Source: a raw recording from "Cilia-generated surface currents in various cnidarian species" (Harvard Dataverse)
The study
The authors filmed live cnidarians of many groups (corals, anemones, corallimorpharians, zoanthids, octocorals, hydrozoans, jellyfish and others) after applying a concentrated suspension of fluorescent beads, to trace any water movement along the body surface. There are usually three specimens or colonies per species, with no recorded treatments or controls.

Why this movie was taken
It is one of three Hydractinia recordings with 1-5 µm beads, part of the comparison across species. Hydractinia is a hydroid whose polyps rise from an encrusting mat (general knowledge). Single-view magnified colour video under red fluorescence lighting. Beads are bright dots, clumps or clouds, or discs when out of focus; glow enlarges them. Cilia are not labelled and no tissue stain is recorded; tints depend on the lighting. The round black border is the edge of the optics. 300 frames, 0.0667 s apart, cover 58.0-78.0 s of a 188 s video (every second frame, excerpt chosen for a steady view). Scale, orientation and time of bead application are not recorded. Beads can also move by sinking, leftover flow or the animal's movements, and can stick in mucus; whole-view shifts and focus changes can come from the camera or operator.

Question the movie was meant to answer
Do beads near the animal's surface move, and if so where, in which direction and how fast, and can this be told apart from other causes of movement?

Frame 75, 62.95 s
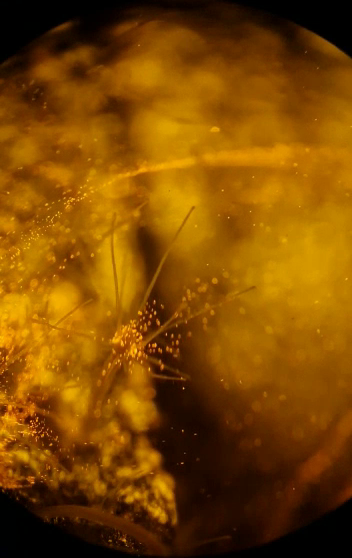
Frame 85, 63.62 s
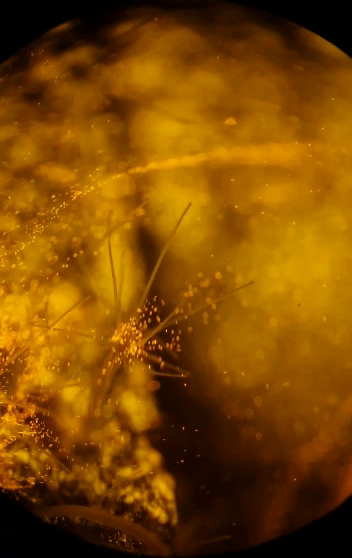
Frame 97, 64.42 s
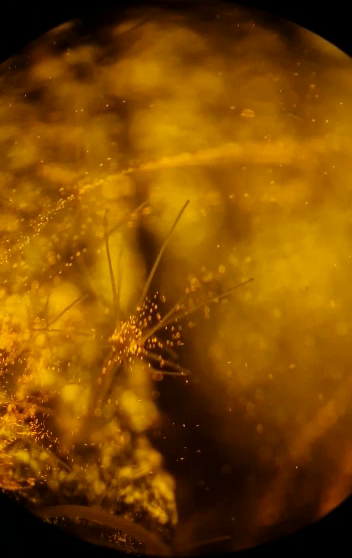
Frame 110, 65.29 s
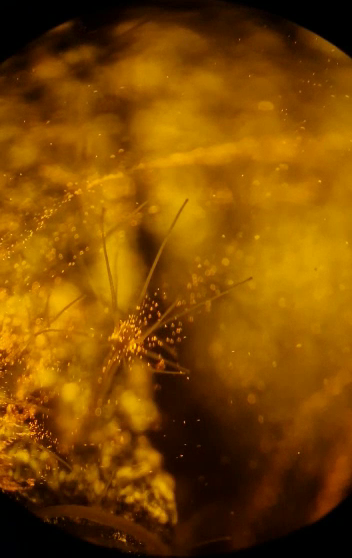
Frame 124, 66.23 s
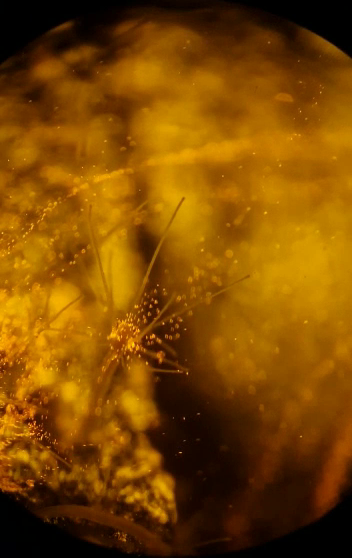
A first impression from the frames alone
A bead clump climbs beside the polyp faster than free beads farther from it. Frames: a large blurred clump below the lower tentacles rises to and past them in about 3.5 s, sharpening as it arrives. Judged by eye on the close-ups, it climbs about twice as far as the sharp free bead just off the tentacle tip, about three times as far as beads beside the mat edge, and nearly as far as beads in open water. The lower tentacles barely move. Established: a no-slip surface slows passing water, so the particle apparently nearest the polyp should be among the slowest. Inference: this is the clearest exception to the notes' statement that no fast layer lies beside visible epithelium. The clump may sit at another depth in the faster stream, be funnelled between the tentacles, or ride a local current along the stalk or crown. The initial blur favours another depth, but its sharpening near the tentacles means it approached their focal plane, so a local current is not excluded.

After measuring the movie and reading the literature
Fast bead clump beside polyp: probably another depth
A clump of tracer beads really does rise past a hydroid polyp's head faster than the sharp beads near it, but it is out of focus, so it more likely rides a passing stream at another depth than a current made by the animal; depth itself could not be measured.

First, what could not be tested: depth. The movie is a single view without a focus series, so the main explanation below is inferred.

The observation holds, for one clump in one movie. It climbs beside the upper stalk at 0.79 px/frame in f77-129, about 40 px, while the sharp bead off the tentacle tip climbs at 0.295 and three mat-edge beads at 0.20-0.42. Twelve open-water tracks cover a median 44 px. The mat and optical rim stay still.

A surface holds back the water beside it, and in-focus beads show this: 11 tracks slow steadily toward the mat/stalk edge (r = 0.995; 0.983 for the 9 nearest). The clump sits well above that line. So do all 4 of 4 blurred tracks near the edge, but two of these are the clump and its follower, leaving two independent ones, both beside the mat below the crown. The clump's fitted disc shrinks from 6-7 to about 3.6 px, against 0.5-1 px for most fits of the tip and edge beads. It is thus out of focus, and the simplest reading is that it overlaps the stalk only in projection and rides faster water at another depth. One late pair shows that depth can matter: a blurred disc rises where sharp beads sink. The stream itself is a passing event, starting near f33-35 and fading by about f200.

Several results go against this reading. In open water blur does not predict speed: 4 of 11 blurred tracks lie above the line, 5 on it, 2 below. Late, 0 of 3 near-edge blurred tracks exceed it, in nearly still water. No sharp bead lies closer than x=164, so the line is extrapolated to the clump. The excess is larger near the crown (0.48 and 0.69) than beside the mat (0.28 and 0.30). And the clump sharpens among the tentacles without slowing.

I therefore give another depth about 70%, funnelling 10%, a local animal-made current 8%. The absence of later climbers weakens a steady current but rests on few particles. The other two Hydractinia movies showed no clear counterpart, in a weak test.

The nearest paper opened, the source PMC13111671, reports no surface currents in Hydrozoa; the passages read do not describe this event. What remains is one undescribed event. Flattening depth into one view could have produced the contrast; averaging did not, since single frames show the clump, and the 20 s excerpt of 188 s limits how many repeats could be seen. The reader's 'another depth' option is favoured; 'clearest exception to no fast layer' is not supported.

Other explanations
Passing flow funnelled between tentacles, about 10%. For: crosses tentacle gaps; excess larger near crown. Against: already fast at f70-90 below the tentacles (-0.74, -0.85), slower not faster at f90-110.
Local current made by the animal (cilia of stalk or crown), about 8%. For: path beside stalk, follower on the same path, speed kept near the crown plane, larger excess near the crown. Against: 2 blurred fast particles beside the mat below the crown; no late climber beside the stalk, though few particles were there to show it; source paper reports no hydrozoan surface currents. The leftward turn toward the head after f130 does not discriminate, because an edge bead far from the crown also turns left.
Water drawn by polyp extension, about 3%: the crown moves only about 0.1 px/frame in f77-129; an outside jolt and extension cannot be separated for the f33 start.
Camera drift, <1%. Self-propelled organism, about 1%: not excluded formally. Remaining about 7%: cannot tell, including mixtures.

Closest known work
PMC13111671 (opened): same dataset; concludes no hydrozoan surface currents. Nothing new is left beyond one undescribed event that does not require overturning this.
PMC10038146 (opened): simulated flow through gorgonian branches, tentacles and pinnules; bears on the funnelling rival; different animal.
PMC13319206 (not opened, abstract): ciliary flow in black corals; another group.
PMC9630545 (not opened, abstract): uses image sharpness for depth in micro-PIV, so focus as a depth cue is known.

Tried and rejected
Camera drift. 'More blur means faster' as a general rule: fails, 4 of 11 in open water. Repeat of the near-edge test in other windows: f50-77 gave 4 of 4 above, but all lie at y 371-382 where tentacles were rising at similar speed, so discarded; f129-180 gave 2 of 3 above, at the positions of the follower and of a mat-side particle, so probably the same particles again; f200-245 had none; f245-295 gave 0 of 3. Capture of the clump at the mouth: lost among crown beads after about f165. My first automatic tracker jumped near tentacles, so disc fits were used. An earlier run failed on a code error.

